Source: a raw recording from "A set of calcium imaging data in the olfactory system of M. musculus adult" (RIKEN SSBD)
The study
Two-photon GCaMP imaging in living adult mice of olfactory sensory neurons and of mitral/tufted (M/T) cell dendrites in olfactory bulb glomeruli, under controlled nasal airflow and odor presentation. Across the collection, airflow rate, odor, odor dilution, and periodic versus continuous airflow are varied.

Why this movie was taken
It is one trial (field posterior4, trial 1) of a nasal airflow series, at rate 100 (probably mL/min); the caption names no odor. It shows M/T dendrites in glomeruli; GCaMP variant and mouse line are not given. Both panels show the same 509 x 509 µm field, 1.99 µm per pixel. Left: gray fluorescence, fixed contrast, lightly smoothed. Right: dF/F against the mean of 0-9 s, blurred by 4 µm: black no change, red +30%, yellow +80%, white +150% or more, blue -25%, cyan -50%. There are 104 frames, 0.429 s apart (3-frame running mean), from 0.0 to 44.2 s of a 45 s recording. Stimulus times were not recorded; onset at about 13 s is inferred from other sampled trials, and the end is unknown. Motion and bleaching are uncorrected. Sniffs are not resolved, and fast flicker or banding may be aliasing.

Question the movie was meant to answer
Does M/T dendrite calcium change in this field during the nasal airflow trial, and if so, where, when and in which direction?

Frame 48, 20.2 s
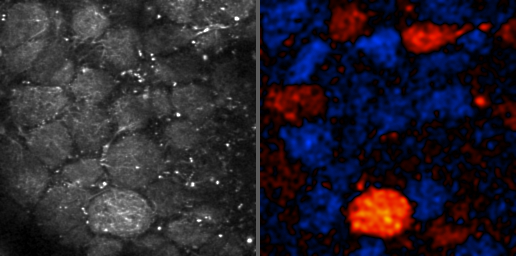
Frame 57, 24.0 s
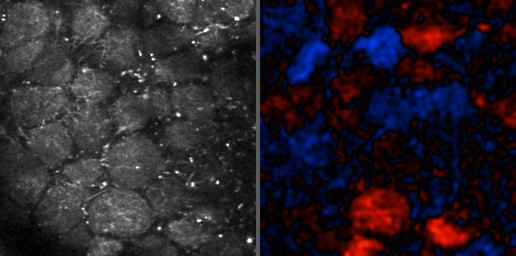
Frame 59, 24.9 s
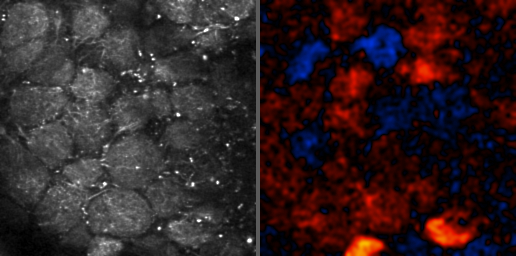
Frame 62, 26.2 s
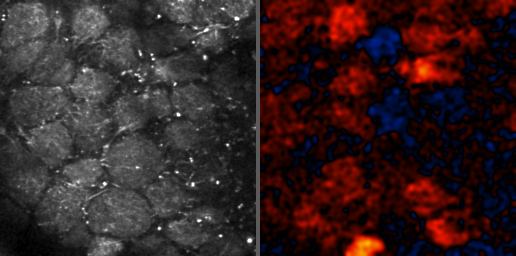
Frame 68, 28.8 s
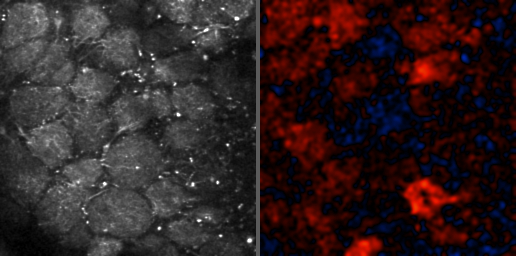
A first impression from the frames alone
A second wave about 10.7 s after onset recruits glomeruli that were mostly suppressed during the first. Frames show several glomeruli that sat below baseline at 16-20 s rising from 24.0-24.9 s while the large oval falls. Of the onset responders, the oval's lower-right neighbour is the main one to rise again. A large breath should re-excite the same sensitive glomeruli, so a near-complementary map suggests an airflow-off code or release from inhibition (inference). Stimulus times are missing, so the link to flow offset is a guess.

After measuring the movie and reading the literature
Four smell glomeruli light up as airflow fades
In one recording of a mouse olfactory bulb, about ten seconds after an airflow response began, the longest-lasting response collapsed and 4 of 20 other measured regions switched on quickly; this looks like a response to the airflow stopping, but with no stimulus log, breathing record or second trial, the cause is untested.

Repeat trials, flow duration and breathing could not be tested, and two tests that could be run went against the reading: the second map is not complementary to the first, and suppression depth does not select the glomeruli that fire in it.

What is seen is narrower. Many glomeruli respond from 13.3 s; one large oval stays raised and wavering until about 23 s. It then falls from +0.60 to +0.07 by 25-27 s. Meanwhile 4 of 20 other ROIs rise sharply, clearly beyond their own quiet behaviour: bottom-left (peak +0.80), below the upper-right responder (+0.53), the oval's lower-right neighbour (+0.45) and the upper wedge member (+0.27). First rises come 10.3-10.7 s after onset. The RMS step over 20 ROIs is 0.257 against a quiet maximum of 0.088, and survives removal of the largest riser. Shift, puncta and background controls are clean. Temporal averaging blurs timing by about 0.4 s but could not make some glomeruli rise as another falls.

Only 3 of 13 ROIs below baseline at 17-22.5 s show the fast rise, and their dips are 1.4-2.2 baseline SD. Ten do not; several recover over seconds, and five remain high beyond 36 s. Onset and off maps are roughly independent: 19 joint tiles against 21 expected, with weak negative correlations. The wedge's lower member and the oval's left flank barely differ from their own swings; the right flank is a slow elevation. Late windows also contain some active regions. ROIs were placed after viewing the maps, so 4 of 20 is not a field-wide rate.

I infer that flow ended near 23 s (about 0.75), mainly from the oval's collapse. Flow-end or circuit excitation (0.40) and altered breathing at flow end (0.35) cannot be separated; an unrelated breath or arousal remains at 0.18. No mechanism is shown.

The nearest paper opened, PMC3578271, already reports odor OFF responses in 2% of 91 responding glomerular regions, duration-following OFF cells, and rebound in 4 of 7 inhibited neurons. PMC3610170 warns that sniff bursts at odor offset mimic off responses. PMC8059884 found M/T suppression nearly always mirrored in glutamate input, which weakens release from lateral inhibition as a default. What is left as new is the airflow setting, in one movie. The likely source paper (seen only as a citation) and PMC6596515 could not be read, so even that may be printed. This is a real event, a single example of a known kind, of modest interest.

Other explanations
Probabilities sum to 1 with the two routes above.
(a) Breathing change at flow end (0.35, inside the 0.75). FOR: PMC3610170 saw sniff bursts at odor offset give apparent responses; five ROIs (left, tilted upper-left, upper-middle, top-left, right flank) stay above half of their rise beyond 36 s, which suggests a changed state. AGAINST: bottom onset ROI, the strongest, does not re-fire (-0.03), nor does upper-right; a differently tuned breath would escape this.
(b) Pure release from inhibition (0.15, inside the 0.40). FOR: 3 of 4 fast risers were below baseline. AGAINST: 10 of 13 suppressed ROIs lack a fast rise, depth is not predictive, and the lower-right neighbour was never suppressed (+0.11).
(c) A deep breath, arousal or movement not tied to flow end (0.18). FOR: nothing logged excludes it. AGAINST: simultaneous collapse of the oval; image shift <=0.25 px, though respiration is not measured by that.
(d) Spontaneous slow activity (0.05). FOR: baseline variability correlates with the step (0.40); late windows also have active regions. AGAINST: RMS step 0.257 vs quiet maximum 0.088. It can explain the wedge lower member and left flank.
(e) Motion, focus, splice or display artefact (0.02): checks.

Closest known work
NEAREST, PMC3578271 (opened): mouse bulb in vivo. 2% of 91 responding glomerular regions were OFF; OFF latency followed stimulus duration; 4 of 7 inhibited neurons rebounded above the prestimulus rate. Same: fast OFF and rebound, also in glomerular regions. Differs: odor, Fura-type dye, mainly juxtaglomerular cells. LEFT AS NEW: only that M/T dendrites show such a pattern in an airflow trial, in 4 of 20 ROIs of one movie, with flow end inferred.
PMC3610170 (opened, passages): M/T imaging; offset sniff bursts mimic odor-off responses. Differs: odor, sniffing measured.
PMC6397952 (opened, passages): M/T cells signalling odor concentration decrements. Differs: odor, no airflow step.
PMC8059884 (opened, passages): M/T suppression nearly always accompanied by suppressed glutamate input, little evidence for lateral suppression. Differs: odor; no offset excitation in passages read.
PMC12506969 (opened, passages): airflow discrimination in mice; no glomerular flow-off map in passages read.
PMC6596515 (Wu et al. 2017): not in the open collection, not read; may report this.
PMC3027679 (abstract only): flow rate reshapes rat odor responses.

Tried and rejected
Drift, focus, duplicate frames and global brightness were tested and rejected. The suppression-step correlation (-0.61) was rejected as evidence because the step subtracts a level close to the suppressed one. The oval's 0.34 Hz waver could be aliasing and has about three cycles, so it was not used. The first draft's 'four or five' fast glomeruli was narrowed to 4 of 20: (85,172) fails the quiet-stretch checks (step ratio 1.9, slope 0.081 vs 0.076).
PROCESSING: the 3-frame running mean blurs timing by about 0.4 s and can make nearby events look synchronous, but cannot create a rise in some glomeruli with a fall in another. Spatial smoothing is smaller than a glomerulus. The missing offset subtraction changes dF/F sizes and inflates or dilutes dim regions, not timing or sign. F0 from 0-9 s makes 'suppressed' depend on a fluctuating baseline. The scan cannot resolve sniffs, so aliased breathing could modulate amplitudes.

